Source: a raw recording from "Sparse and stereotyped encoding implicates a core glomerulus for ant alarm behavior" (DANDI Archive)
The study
The authors image the antennal lobe, the brain's first smell centre, in living clonal raider ants (Ooceraea biroi) while giving alarm pheromones, general odorants or paraffin oil (control). They ask how alarm pheromones are represented across glomeruli and how alike this is between individuals.

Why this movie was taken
It is one of many recordings, from the one-sided alarm pheromone set, and was not chosen for what it shows. A worker 97-104 days into adulthood received 3% 4-methyl-3-hexanol, an alarm pheromone, from 2.3 to 7.3 s. GCaMP6s in olfactory sensory neuron axons brightens as calcium rises. Right antennal lobe, described as up lateral and right anterior, though the picture may be rotated or mirrored. Left panel: fluorescence, fixed contrast, dim planes brightened. Right panel: largest rise over the first two volumes, black 0% or less to white +190%; falls are not shown. Each frame is a maximum projection of 8 of 33 planes (35-140 µm deep, 15 µm apart), so depths overlap. 40 frames, about 1.2 s apart, 0 to 47.18 s; 0.385 µm per pixel. Sideways shifts were corrected per plane; depth drift, tissue movement and bleaching were not, and can cause speckle, patches or bright edges.

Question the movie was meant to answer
Does fluorescence in the antennal lobe change around the odour pulse, and if so where, when and for how long?

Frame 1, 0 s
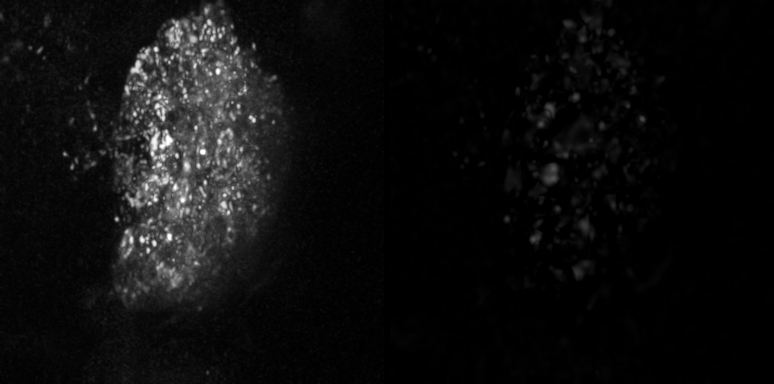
The antennal lobe is resting before the odour arrives, and its resting fluorescence shows the input layer the pheromone will have to drive. Sensory neurons in the antenna send axons to this lobe, where axons expressing the same odorant receptor generally converge on one glomerulus, a ball of neuropil in which they synapse onto projection neurons and local interneurons. Clonal raider ants have about 500 glomeruli, so a smell can be encoded by which ones become active. GCaMP6s sits only in the sensory axons, so this movie reports the input, with calcium rising when spikes open calcium channels in the terminals; the output neurons are unseen.

The axon terminals fill an elongated, densely packed lobe of bright grains and small ring-like outlines, probably axons wrapping glomerular cores, although overlapping depths blur individual boundaries. Resting brightness mixes sensor amount, calcium and perhaps autofluorescence, so bright spots need not be active.

Faint, scattered rises, including one rounded patch in the central lobe, precede the odour. Because this volume is half of its own baseline, they mean only that it was brighter here than the next one, through spontaneous activity, noise or slight movement. The pulse at 2.3 s will test whether 4-methyl-3-hexanol recruits few glomeruli or many. It is tested here as an alarm pheromone; the alarm compounds identified from this species' own head are the close relatives 4-methyl-3-heptanone and 4-methyl-3-heptanol (PMC9941220).

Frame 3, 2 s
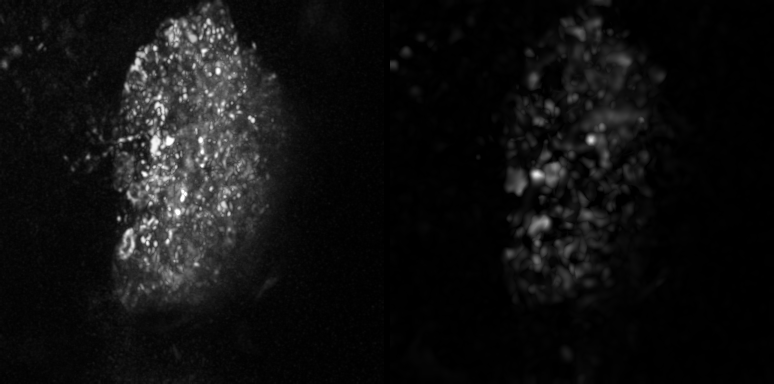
The antennal lobe may be receiving its first pheromone-driven input, but this volume cannot yet separate that from tissue movement. It begins around the pulse's onset, and the odour still has to reach the antenna, bind receptors and trigger spikes before calcium builds up in the terminals.

A few compact, glomerulus-sized patches near the middle of one lobe edge now rise well above baseline, as would be expected if axons sharing a receptor fired together. However, two of them, including the rounded patch noted earlier, were also raised at 0 s and weak at 1 s, so they fluctuate without odour.

The tissue is probably shifting in depth as well: beaded axons beside the lobe and a strand outside it had already come into view by 1 s, a diffuse band across the lobe also predates the pulse, and fine speckle is now widespread. A true odour response should keep the same glomeruli active through the next few volumes.

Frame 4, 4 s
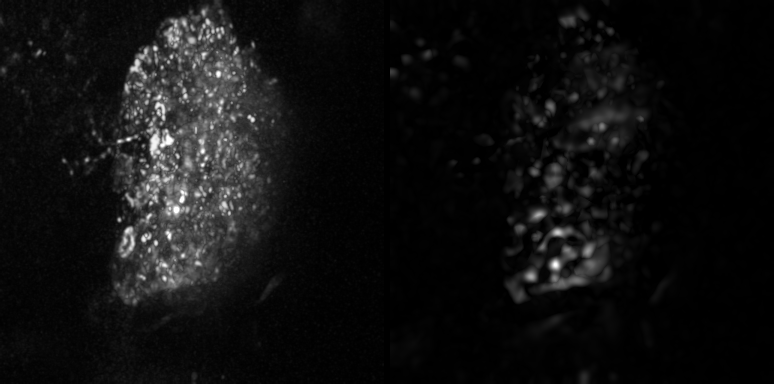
The pheromone is now being delivered, but the sensory axons do not yet show a clear, sustained response. Most of the compact patches seen at 2 s have faded, including those at the lobe edge, although the rounded one persists weakly. Axons still driven by the odour should have held or gained calcium, so those patches were more likely spontaneous activity or movement.

The strongest rises have moved to one end of the lobe (medial, if the stated orientation holds), where a cluster of spots, a curved rim and a broader patch now stand out. Newly driven glomeruli could produce the spots and patch. However, a thin band also follows the lobe's border, the neuropil there looks brighter and sharper, and strands outside the lobe have become clearer. Tissue shifting in depth would explain all of these together, so movement probably contributes much of the change. Any glomerular input hidden within it should stay in place over the next volumes.

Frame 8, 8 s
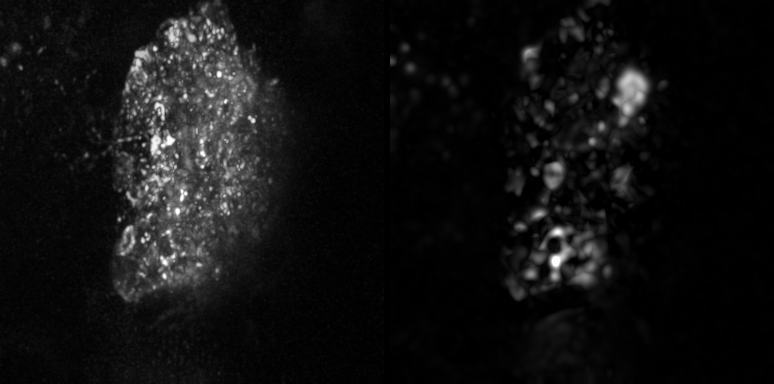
The sensory axons now show their first convincing candidate for a pheromone response, and it is local. Near the anterior edge toward the lateral end (if the stated orientation holds), a compact patch goes from no distinct rise at 6 s to clear at 7 s and strong at 8 s. This abrupt, focused climb suggests that axons converging on one glomerulus, or a few neighbours, fire together and accumulate calcium in their terminals. Receptor neurons usually respond within a fraction of a second, so a rise about 5 s after the stated pulse onset probably includes slow odour delivery. In a related study of this lobe, odour air was redirected with a 3 s delay and the first five volumes served as a pre-response baseline (PMC11265976).

A fainter patch near the anterior edge, medial to the first, roughly doubles its rise from 7 to 8 s, almost in step, so it is a second, weaker candidate. A cap-shaped patch at the posterolateral edge has also been rising since 6 s. The rounded central patch strengthens at 7 s and slips back a little at 8 s, but it was active before odour, so its link is weaker.

The medial cluster collapsed at 5 s and returned in nearly the same pattern, supporting movement there. Strands beside the lobe fade by 8 s, so depth shift still continues; whether the new patches persist will matter.

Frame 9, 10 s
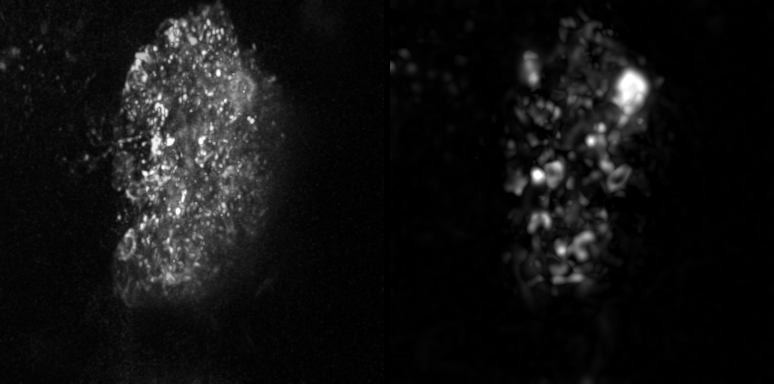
The sensory axons feeding the anterolateral patch are still gaining calcium more than 2 s after the pulse ended, making this the strongest candidate for a pheromone response. The patch, about 14 µm across, keeps its position and outline while its rise reaches the top of the scale, and it now stands out as a rounded glow in the fluorescence itself. One glomerulus, or a tight group, thus seems to dominate the visible input. GCaMP6s decays slowly, but a continued climb suggests that the axons are still firing, probably because odour reaches the antenna late or lingers there.

The fainter anterior patch strengthens too and sharpens into a ring, as would active axons around a glomerular core, although an edge shifting into view could look similar. The rounded central patch holds without growing. Its bright neighbour flares, but that spot was already bright at 2 s, before any response, so it is a poor candidate. The cap at the posterolateral edge gives way to a broader patch with a new bright spot, a change of shape that suggests movement as much as input.

The medial cluster rearranges and its dark-centred ring disappears, again favouring movement there. Movement alone explains the steadily growing anterolateral patch less well.

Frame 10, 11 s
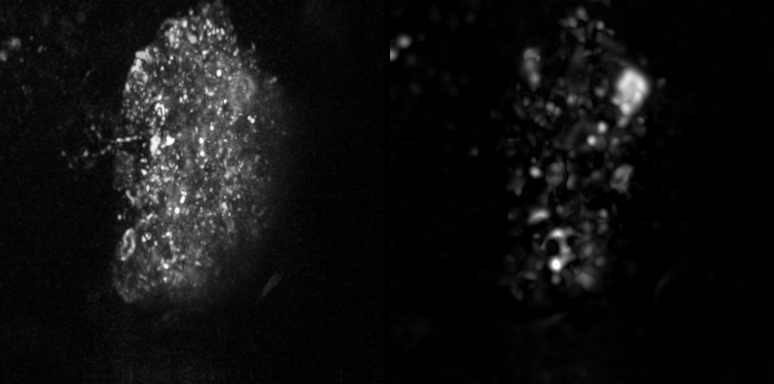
The sensory axons feeding the anterolateral patch have probably stopped gaining calcium and may be starting to recover. The patch keeps its place and outline, but most of its core drops from the top of the scale to slightly below it. Firing that wanes as odour clears or receptor neurons adapt, followed by slow calcium removal and GCaMP6s decay, would give this gentle turn, though one volume cannot establish it.

The rounded central patch loses much of its rise and its bright neighbour dims, so neither tracks the anterolateral patch closely. The posterolateral patch also weakens, while the anterior ring persists, partly filled in.

The medial cluster regains its dark-centred arch as the strands outside the lobe sharpen, so the tissue has probably shifted back in depth. Because the anterolateral patch survives these rearrangements, a calcium response there is more convincing, although the same shift could contribute to its small dip.

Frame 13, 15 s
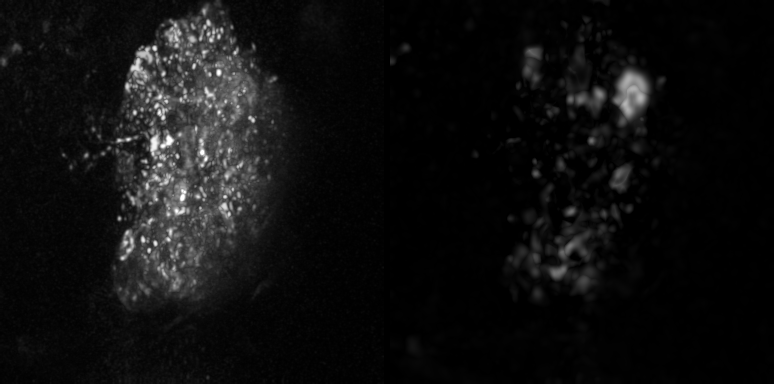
The sensory axons feeding the anterolateral patch are now recovering, but slowly: most of the step down comes by 12 s, and the rise then slips only slightly to 15 s, still well above baseline more than 7 s after the pulse ended. Its place and outline hold, while its glow in the fluorescence becomes less distinct. GCaMP6s decay alone would probably be faster, so lingering odour or continued firing may be keeping terminal calcium raised.

The anterior patch, first faint at 8 s, keeps its position and much of its strength throughout, making it a second, weaker candidate for glomerular input. The small posterolateral patch also survives, and a few spots beside the main patch strengthen from 13 s, too recently to interpret.

By contrast, the rounded central patch brightens at 12 s and is nearly gone at 15 s. The medial arch and its bright spot hold until 13 s, then collapse. At 15 s the grain of the neuropil looks more like the starting volumes than at any time since the odour began, so the lobe has probably moved back near its original depth. Movement-made rises should vanish there, and most do; the anterolateral and anterior patches stay, which strengthens the case that both carry calcium.

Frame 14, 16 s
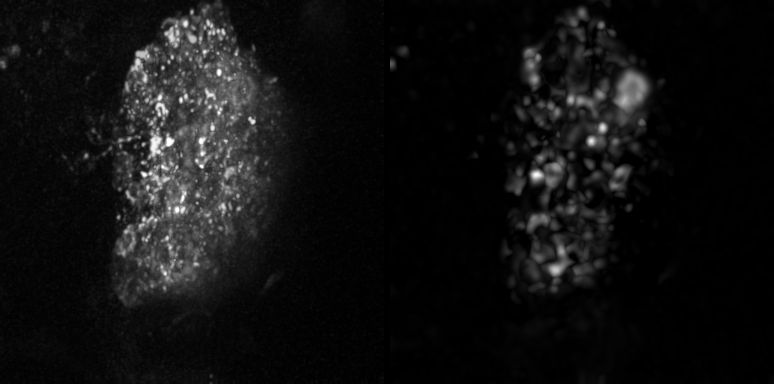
The sensory axons of the anterolateral patch continue their slow recovery, while a lobe-wide shift in the tissue now obscures most weaker signals. The main patch dims further but keeps its place and rounded outline nearly 9 s after the pulse ended, so calcium in those terminals probably remains above rest. Its patchy interior evens out, which could reflect the shift as much as calcium clearing.

Small rises now appear across almost the whole lobe within one volume, as grains in the neuropil rearrange and a strand beyond the anteromedial edge sharpens. Pheromone input would hardly start everywhere at once this late, so movement in depth is the likelier cause. The rounded central patch and its bright neighbour seem to return with it, which weakens their claim to be odour-driven.

The anterior patch holds its position, now more ring-like, and remains the second candidate. The posterolateral patch breaks into spots, and the group beside the main patch changes shape, so both are less convincing.

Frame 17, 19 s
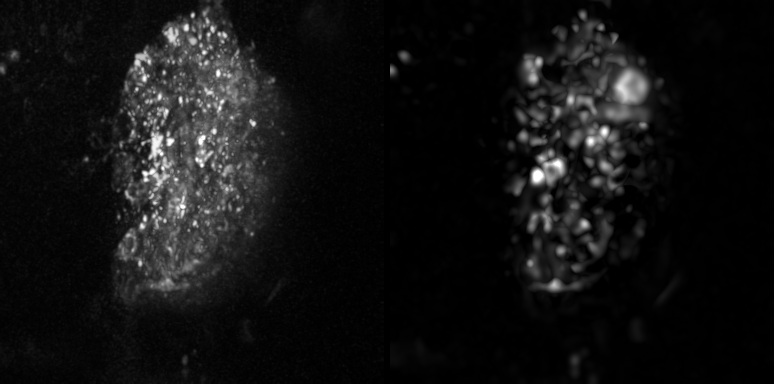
The sensory axons of the anterolateral patch have stopped recovering: their signal rises again at 17 s and remains raised at 19 s, almost 12 s after the pulse ended. Renewed firing, perhaps from lingering odour, could refill the terminals with calcium. However, the patch also goes from an even glow to a bright rim around a dimmer core, as would a glomerulus moving through the imaged depth. The dimming at 16 s was therefore not simply steady calcium clearance.

A smooth band emerges just medial to this patch at 17 s and persists. It could be late input to neighbouring glomeruli, but its diffuse, elongated shape fits displaced neuropil at least as well, especially as a similar band was there before the pulse.

Movement clearly continues: beaded axons beside the posterior edge fade, a thin medial border sharpens and new spots appear beyond it. The central patch and its neighbour brighten during this shift, so they gain no support. The anterior patch thins and starts to open on its anterior side by 19 s, but still outlines the same dark core in the same place. It therefore remains the second candidate, dimmer through clearance, depth shift or both.

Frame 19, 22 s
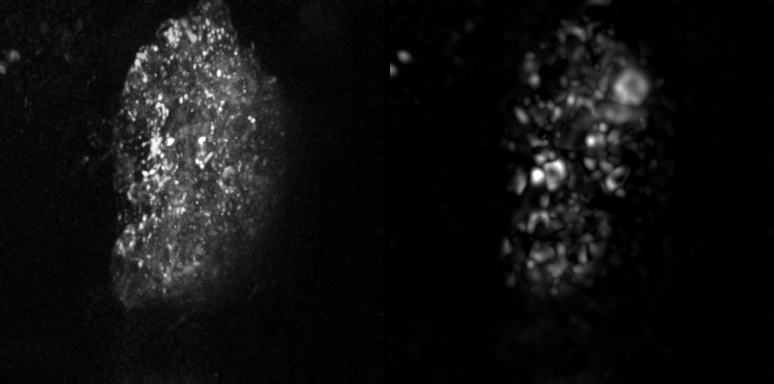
The sensory axons of the anterolateral patch resume their decline, but slowly: their rise eases from 19 to 22 s while the patch keeps its place and outline, still well above baseline more than 14 s after the pulse ended. Calcium is probably clearing gradually from these terminals. The rim stays brighter than the core, as might be expected if axons wrap a glomerular core, although a changed depth could give the same look. The smooth band just medial to the patch fades only partly, so it remains either late input or displaced neuropil.

Near the anterior edge, the second candidate keeps its dark-centred outline through 21 and 22 s. A shape held in one place while the surroundings rearrange fits input to one glomerulus. The posterolateral patch dims.

The thin medial border and the strands beyond it vanish by 21 s, and new patches fill the medial neuropil at 22 s, so depth is still shifting. The central patch and its neighbour stay bright throughout, but their earlier fluctuations still prevent linking them to odour.

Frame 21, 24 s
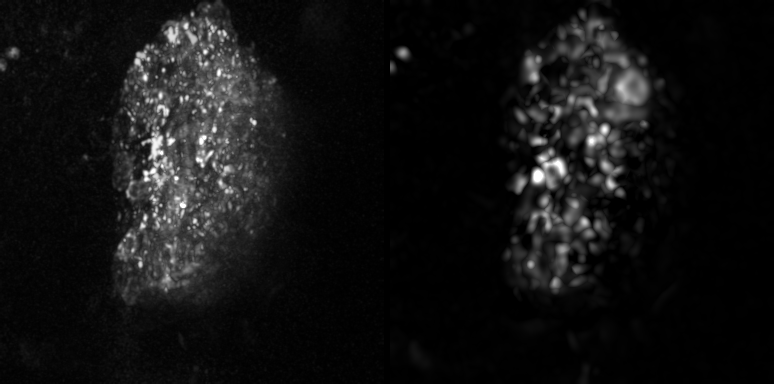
The sensory axons of the anterolateral patch hold their calcium signal nearly level from 22 to 24 s, almost 17 s after the pulse ended, with the place and outline unchanged. Terminal calcium probably remains well above rest, outlasting what GCaMP6s decay alone would usually give, so odour may linger or some firing may continue. Small rises spreading through the lobe in the same volumes may also prop the signal up, so the pause is not good evidence of new firing. The rim still outshines the core. The smooth band just medial to the patch dims at 23 s and is back by 24 s, which fits moving neuropil better than fading input.

The anterior ring opens into a crescent at 23 s and by 24 s shows mainly as two bright ends, still around the same dark core. It keeps its place, so it remains the second candidate, with its far side probably shifting out of view. The posterolateral patch brightens again, so its dimming at 22 s was not a lasting recovery.

Depth is still shifting: faint patches and strands appear beyond the medial edge at 23 s and weaken at 24 s, while the medial neuropil rearranges. The central patch and its neighbour stay bright, still without a clear link to odour.

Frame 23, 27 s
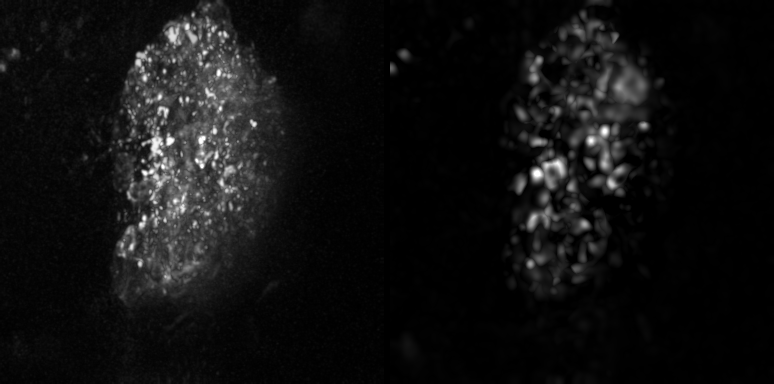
The sensory axons of the anterolateral patch still have calcium above rest about 19 s after the pulse ended. Their rise eases at 25 s, to about half its peak, then drops further by 27 s as the rim fades toward the core's level. Gradual clearance probably continues, but the step coincides with a tissue shift: beaded axons reappear beside the posterior edge and strands show beyond the medial one. A similar dimming at 16 s reversed during movement, so this drop cannot be read as a faster recovery. The smooth band just medial to the patch dims with it, which fits shared calcium decay or shared displacement.

Near the anterior edge, the crescent fills back into a fuller ring around its dark core. Movement is changing how much of it is seen, but a structure that keeps returning at one place is more likely a real glomerular outline than speckle. The posterolateral patch shrinks into spots. The central patch stays strong while its neighbour loses about a third of its rise; their persistence still does not tie them to the odour.

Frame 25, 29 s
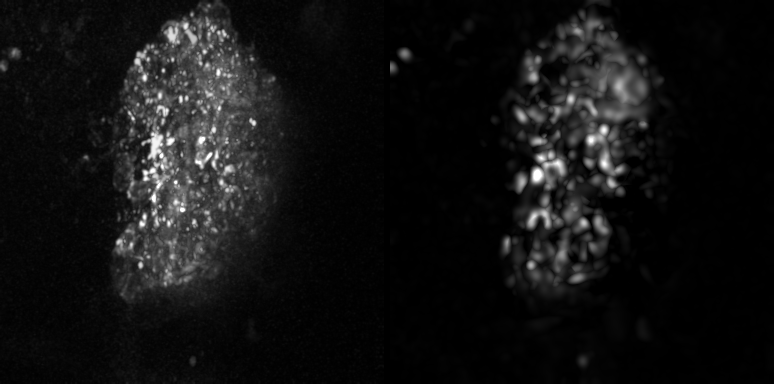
The sensory axons of the anterolateral patch probably still hold calcium above rest nearly 22 s after the pulse ended, but movement now blurs how much. At 28 s most rises across the lobe weaken together, including the central patch, as the neuropil partly regains its starting appearance, while the anterolateral patch keeps its place as a ring around a dimmer core. Its survival fits calcium shared across a whole glomerulus better than a few displaced bright grains.

By 29 s many of the lost rises return, and the anterolateral patch brightens on its posterior side while its outline merges into a haze over the adjacent neuropil. Late recruitment of neighbouring glomeruli could spread this way. However, the central patch and a horseshoe-shaped medial outline brighten in the same volume, and a curved strand beyond the medial edge appears at 28 s and fades by 29 s, so tissue shifting in depth and back is likelier.

The anterior crescent also dims at 28 s and brightens at 29 s, chiefly as two spots on its near side. It stays in place, so it remains the second candidate, but its strength now follows depth too closely to time its recovery.

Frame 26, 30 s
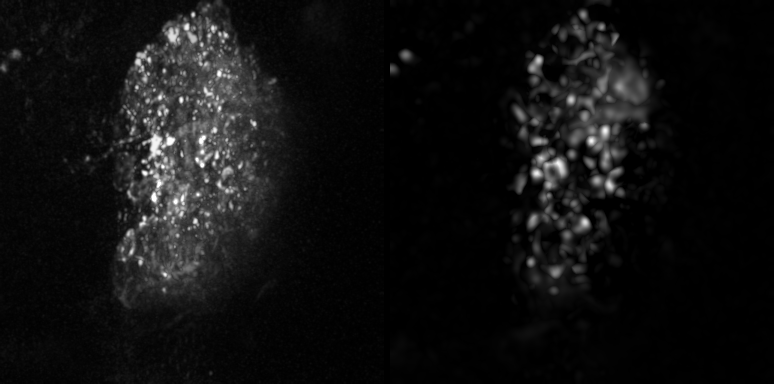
The sensory axons of the anterolateral patch probably still hold calcium above rest almost 23 s after the pulse ended, but their rise is weaker than at 29 s. The patch dims and softens, losing most of its distinct ring, while its posterior side remains slightly brighter. Continued calcium clearance could contribute, but so could the glomerulus leaving its best-sampled depth.

The haze over the neighbouring neuropil breaks up within this one volume. Having appeared and gone in step with the tissue shift, it is now less likely to be late recruitment of neighbouring glomeruli. The smooth band just medial to the patch persists, still unresolved.

Tissue movement is clear: a strand sharpens beside the posterior edge, a faint strand shows beyond the medial one, and the medial horseshoe loses one of its limbs, leaving isolated spots. The central patch keeps its dark-centred outline while its bright neighbour dims sharply, so the two are not tightly linked. The anterior crescent keeps its outline around the dark core.

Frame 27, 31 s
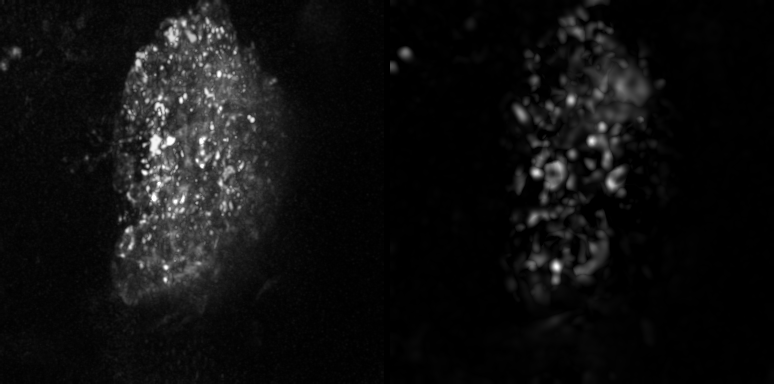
The sensory axons of the anterolateral patch probably still hold calcium slightly above rest about 24 s after the pulse ended. The patch dims only a little from 30 to 31 s and keeps its place, with a dim core showing again inside a soft rim. Because that rim blurred and returned within about a second, its visibility probably follows depth more than firing. The smooth band just medial to the patch fades as well, which fits either waning input or displaced neuropil.

Tissue movement explains most other changes. In the medial neuropil a bright spot and a curved band on its anterior side, both seen during the first shifts at 4-7 s, return in a single volume as beaded axons beside the posterior edge fade and faint strands show beyond the medial edge. Many small rises weaken across the lateral and central lobe, and the central patch evens into a softer ring. Such a broad, simultaneous loss fits a shift better than synchronized recovery.

Near the anterior edge, the crescent fills into a more complete ring around its dark core and brightens as the lobe around it dims. It does not simply follow the lobe-wide change, so a second, weaker input remains plausible there.

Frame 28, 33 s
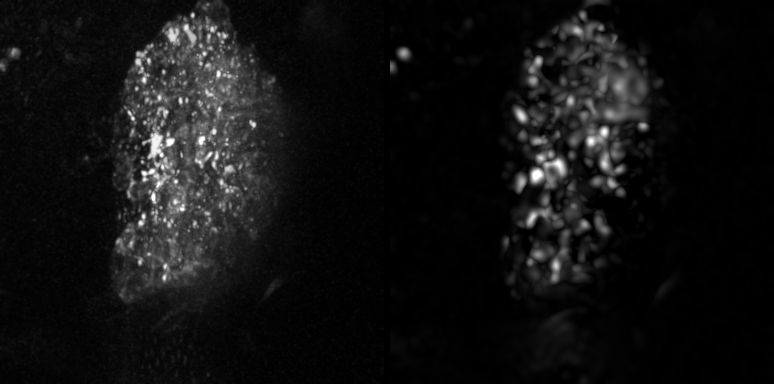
The sensory axons of the anterolateral patch probably still hold some calcium above rest about 25 s after the pulse ended, but this volume says more about tissue movement than about firing. The patch keeps its place and brightens slightly, with a clearer rim around its dim core. The smooth band just medial to it also strengthens, so its dimming at 31 s was not simply waning input.

Small rises return across almost the whole lobe within one volume, reversing the loss seen at 31 s. A second wave of pheromone input would be unlikely to start everywhere at once this late. Meanwhile, the medial curved band breaks up, beaded axons beside the posterior edge fade further and a strand beyond the medial edge sharpens, so a depth shift is the likelier cause.

The central patch brightens unevenly and its neighbour recovers strongly; these recurring changes accompany movement and still give no sign of odour input. The anterior crescent is reduced to its two bright ends, still bordering the same dark core, so its small loss here probably reflects depth as well.

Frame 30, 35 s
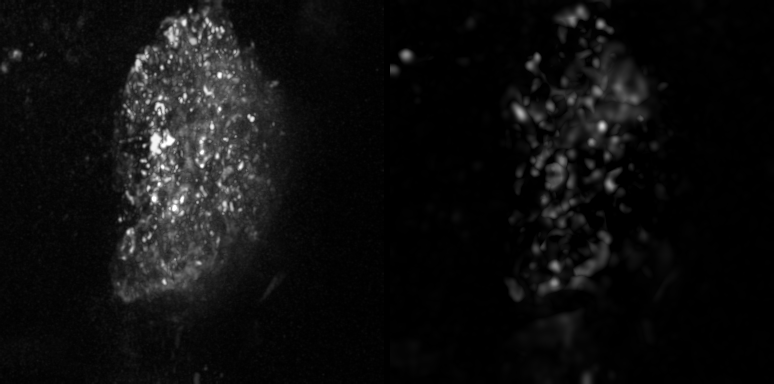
The sensory axons of the anterolateral patch probably still hold a little calcium above rest almost 28 s after the pulse ended, but their latest fall is mixed with tissue movement. From 33 to 34 s the patch hardly changes; by 35 s it dims while keeping its place and its ring around a dim core. The smooth band just medial to it weakens too, without disappearing. The anterior crescent falls more steeply, to a thin remnant that still hugs its dark core, so both candidate inputs are now weak.

Rises across nearly the whole lobe collapse within that last volume. So many terminals would hardly lose calcium in step, so a depth shift is likelier. The lobe seems to revisit an earlier position: as at 31 s, the medial curved band is back and the central patch is a dim, even ring, now with its bright neighbour nearly gone. Repeated back-and-forth motion, perhaps from muscles or haemolymph flow, could explain this. The posterolateral patch survives, dimmer, but its earlier fluctuations keep its link to the odour weak.

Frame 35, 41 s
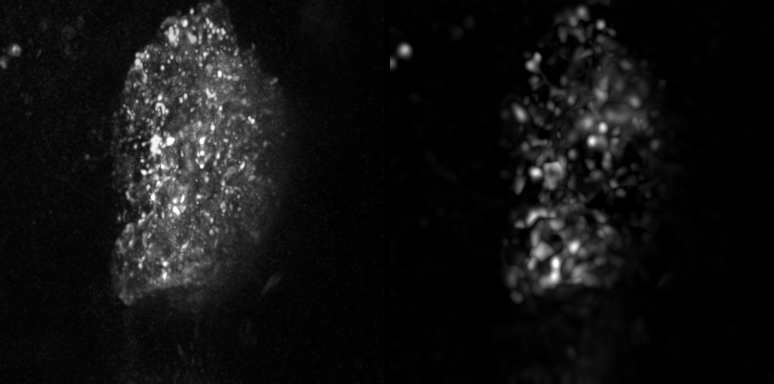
The sensory axons of the anterolateral patch may still hold a little calcium above rest almost 34 s after the pulse ended, but the patch no longer gives a clean readout. It brightens slightly at 36 s, keeps a partial rim at 38 s, then loses its ring and breaks into haze and spots by 40-41 s. Calcium clearance probably contributes, although a depth shift could also disperse the outline. The anterior crescent stays recognisable until about 39 s and fades by 40-41 s, so the second candidate wanes over much the same period. The smooth band just medial to the main patch strengthens from 40 s as the patch fades, so the two need not share one decay; displaced neuropil explains this at least as well as new input.

The central patch persists while its bright neighbour appears at 36 s, vanishes at 40 s and returns at 41 s. Two spots medial to the main patch vary with it, one losing about half its rise, which favours shared movement. In the medial neuropil, the curved band shows at 38 s, a thin arch replaces it at 39-40 s, and bright patches fill the area at 41 s, too late and too changeable to count as a pheromone response.

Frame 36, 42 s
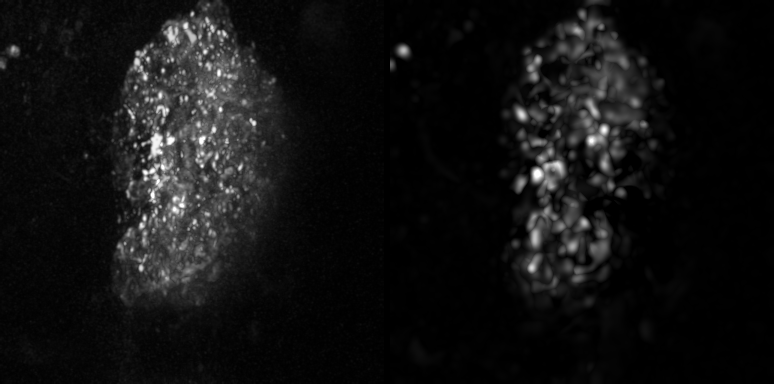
The sensory axons of the anterolateral patch show no clear return of their response: almost 35 s after the pulse ended the patch is still a dim, ringless haze, brightening only slightly along with the neuropil around it, so any calcium left above rest is now hard to separate from displaced neuropil. The smooth band just medial to it dims within this one volume, so its strengthening from 40 s was not a lasting new input.

Tissue movement accounts best for the largest change. The bright medial patches of 41 s are replaced by different spots and a curved band on the anterior side, while the lobe's sharp medial border softens and a strand beyond it disappears. GCaMP6s signals would not usually fade and reappear elsewhere so quickly, so those patches were probably structures passing through the imaged depths.

The central patch brightens only slightly, but its neighbour doubles in this one volume, and the two spots medial to the main patch persist. Such unequal changes suggest that the shift affects depths unequally; none of them links these structures to the pheromone.

